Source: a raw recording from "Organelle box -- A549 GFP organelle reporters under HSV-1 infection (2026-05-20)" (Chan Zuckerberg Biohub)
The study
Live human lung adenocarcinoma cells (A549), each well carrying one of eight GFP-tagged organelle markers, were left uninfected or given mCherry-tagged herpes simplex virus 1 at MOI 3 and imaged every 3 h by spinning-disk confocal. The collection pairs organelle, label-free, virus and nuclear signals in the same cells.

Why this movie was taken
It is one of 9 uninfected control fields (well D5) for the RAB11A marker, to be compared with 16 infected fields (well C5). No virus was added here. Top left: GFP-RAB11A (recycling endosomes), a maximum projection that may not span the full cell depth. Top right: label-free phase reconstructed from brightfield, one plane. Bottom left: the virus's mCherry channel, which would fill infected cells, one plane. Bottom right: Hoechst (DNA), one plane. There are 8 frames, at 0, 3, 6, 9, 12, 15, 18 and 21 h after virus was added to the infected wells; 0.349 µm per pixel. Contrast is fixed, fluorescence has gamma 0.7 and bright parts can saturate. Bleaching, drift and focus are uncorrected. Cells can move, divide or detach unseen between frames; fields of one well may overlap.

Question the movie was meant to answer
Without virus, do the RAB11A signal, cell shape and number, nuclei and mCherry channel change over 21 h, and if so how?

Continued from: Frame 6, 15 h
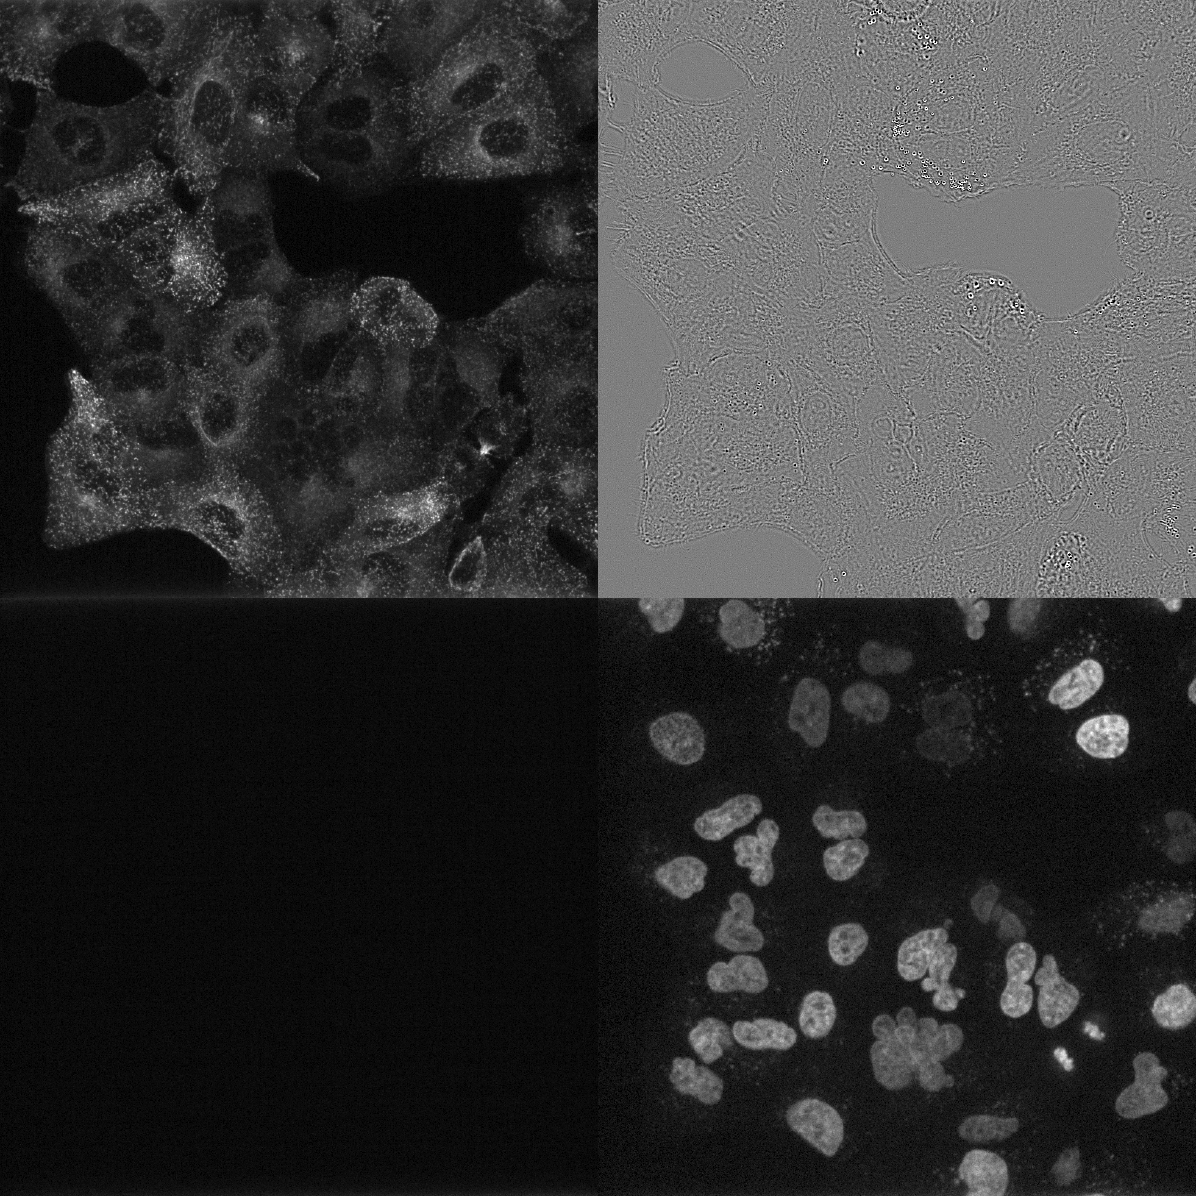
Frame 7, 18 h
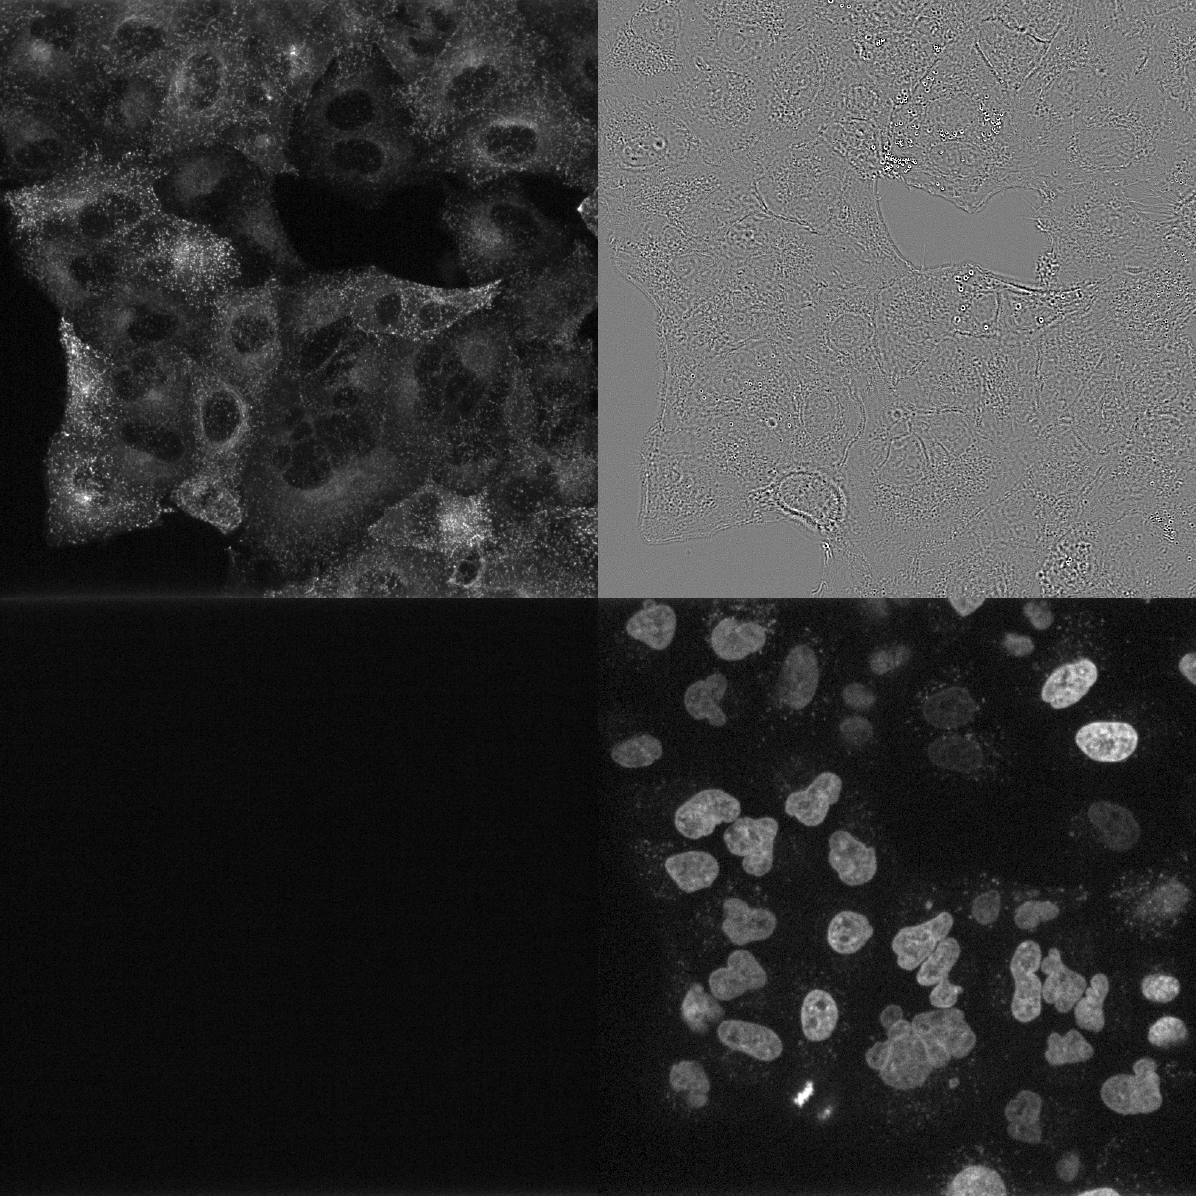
The uninfected cells keep dividing and closing gaps. At the lower margin, the cell with a large oval nucleus has rounded on retraction fibres and dispersed its RAB11A puncta; its chromatin forms a compact bar, probably a metaphase plate, with a small separate mass that may be an unaligned chromosome. The 15 h late-division pair now has two lobed, decondensed nuclei in re-spread cells. Its bright RAB11A focus is gone, consistent with abscission being completed, though that step was not seen. At the right edge, two smaller nuclei replace one, probably another division. One of the upper daughters, born before 3 h, has probably divided too: two small nuclei, each with its own RAB11A focus, lie where it was.

The many-lobed nucleus persists in a broad, flat cell, favouring a failed division that the cell has so far survived. The central vesicle-rich cell now proves to be a pair stretched along the gap: a clear cell border, lined with RAB11A puncta, separates its two faint nuclei. Its earlier small bodies were therefore more likely daughter nuclei than fragments.

Spreading has filled the upper-left hole and halved the upper gap. The mCherry channel remains empty.

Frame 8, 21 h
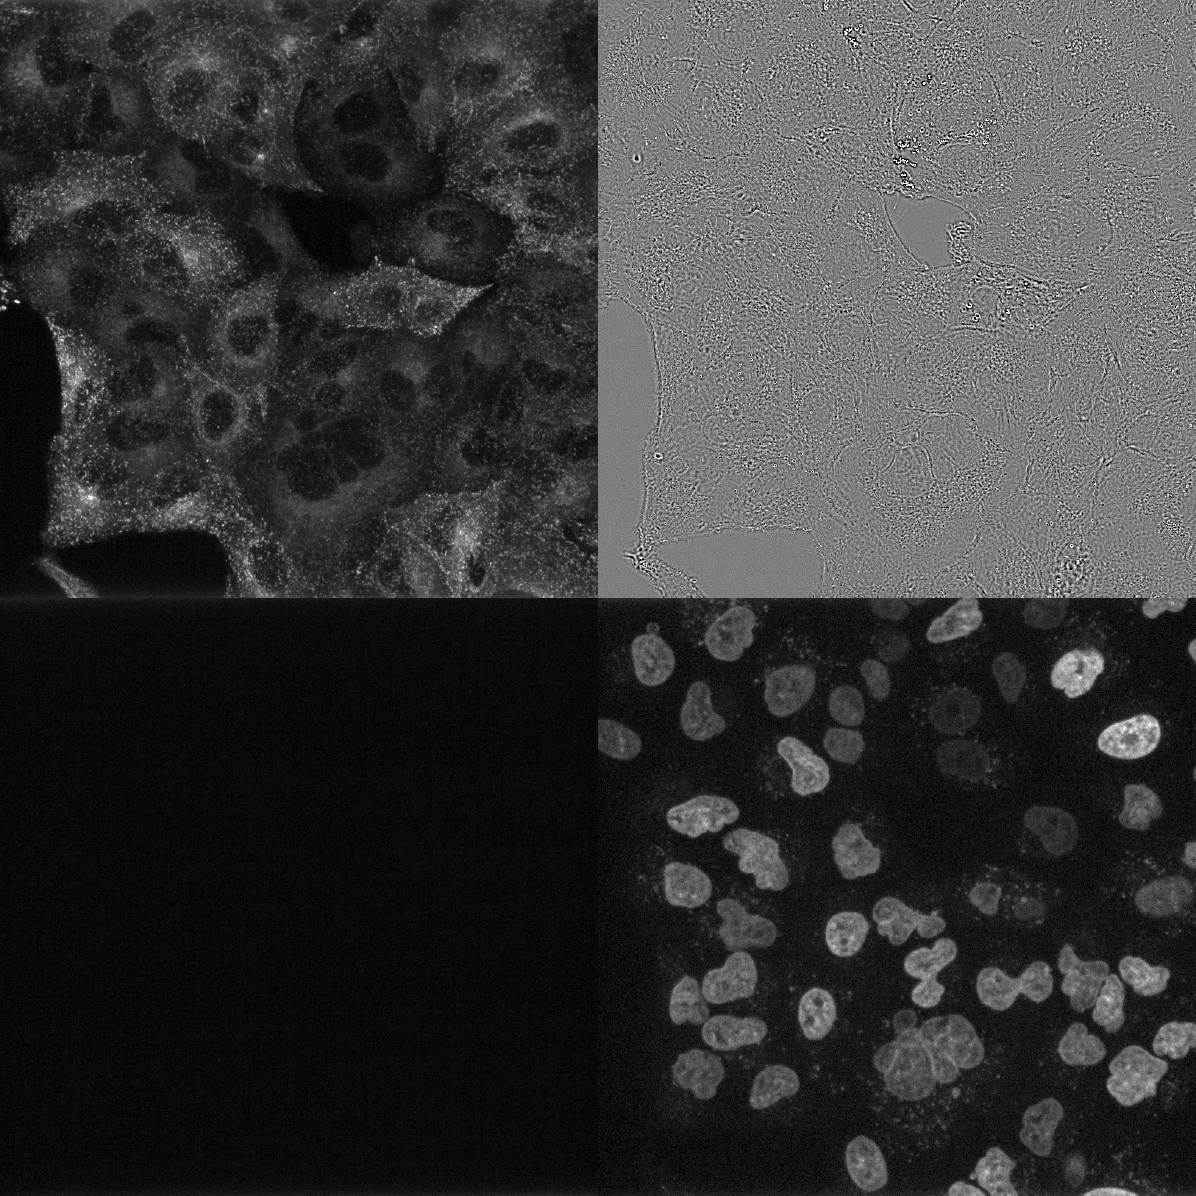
The uninfected cells end the series flat and nearly confluent, covering about 94% of the field, with no mitotic figure left in view. The metaphase cell at the lower margin has probably divided: two smooth interphase nuclei now sit apart, in RAB11A-bearing cells flanking the concave free edge. Its small separate chromatin mass is no longer visible; it may have joined a daughter nucleus or left the plane.

Crawling has closed about two thirds of what remained of the upper gap, mainly because the right-hand cell has pushed a ruffled front into it and carried its dim nucleus about 20 µm inward. The vesicle-rich pair below the gap is slightly less stretched and keeps one faint nucleus on each side of its border.

The many-lobed nucleus persists, and a neighbouring bilobed one has become a dumbbell with a thin neck, perhaps deep lobing or a chromatin bridge.

Over 21 h, RAB11A stayed punctate, dispersing and reclustering around divisions, while faint nuclei proved compatible with survival. Hoechst dimmed in dividing and non-dividing nuclei alike, so its loss does not report death. Without virus, these cells proliferate, spread and acquire some abnormal nuclei; mCherry stays empty.

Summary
These A549 cells recycle membrane through RAB11A endosomes while they crawl, spread and divide. GFP-RAB11A stayed punctate over a cytosolic haze, gathering near many nuclei and along some free margins. Its puncta dispersed as cells rounded and often reclustered as daughters flattened, which probably tracks reorganisation of microtubules and the recycling compartment. A mitotic cell at 0 h had given two spread daughters by 3 h, one of which probably divided again by 18 h. No rounded mitosis was in view at 6 h, but further divisions appeared at 9, 12, 15 and 18 h, with the most new nuclear pairs at 15 h. By 21 h about 30 nuclei had become slightly more than 50, partly through cells entering the field. Retraction fibres kept dividing cells anchored, and daughters re-spread into the gaps that rounding had opened. Cell cover rose from about 60% to 94% of the field, leaving a small upper gap and open substrate at the left and lower left. Some nuclei became strikingly lobed, the largest after a probable failed division seen between 12 and 15 h.

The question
The movie answers this clearly for growth, shape and mCherry, but only partly for RAB11A. mCherry stayed at background at all eight times, whereas the same measure rises about ninefold in an infected field. Cells multiplied, spread and lost free edges (compare 0, 12 and 21 h). Most nuclei remained intact; chromatin condensed and decondensed with division, and a few nuclei became multilobed or dumbbell-shaped (15, 21 h). Two other fields of this well also hold lobed nuclei, some already at 0 h, so lobing alone is not a sign of infection. Nuclear Hoechst fell by about 45% here and by nearly 40% in those two fields, including in nuclei that did not divide; bleaching, dye loss and dilution cannot be separated. RAB11A remained punctate, and the clearest changes followed rounding, division and spreading. Its mean signal per cell-covered area dipped by about 20% at 15 h and ended within 10% of the start. Its edge clusters were less prominent in the confluent interior at 21 h, but bleaching, cell thickness, variable expression and projection prevent a claim about RAB11A abundance. Fields of one well cannot show well-to-well variation.

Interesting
1. Blurred chromatin masses at 12 h became one many-lobed nucleus by 15 h, which persisted in a large flat cell to 21 h. Mitotic slippage is likelier than failed cytokinesis, with moderate confidence: in other human cells slippage leaves one deformed nucleus, cytokinesis failure two (PMC13672370). Its precursor was already irregular, with a satellite, and fusion is possible. Imaging every few minutes with labelled histone and tubulin, with and without Hoechst and at lower light dose, would separate mechanism from imaging stress.

2. A bright RAB11A focus lay between two compact chromatin masses at 15 h and was gone at 18 h. RAB11 and its effector FIP3 enter the furrow and midbody in other cells, and losing FIP3 impairs abscission (PMC3310825). Here it is one cell at one time; confidence is moderate for location and low for function. Midbody co-labelling, then RAB11A depletion with timing of abscission, would test it.

3. Faint nuclei did not mean arrested cells. The central vesicle-rich cell had one faint nucleus until 6 h and by 18 h was two cells with a border between them, so it probably divided without a mitotic figure being caught. Two other faint nuclei near the top, with Hoechst specks around them, stayed side by side and showed no division. Dye efflux or vesicular trapping could explain the weak staining; confidence is low. ABCG2 inhibition, lysosome labelling, fixed DNA staining and EdU would distinguish these.

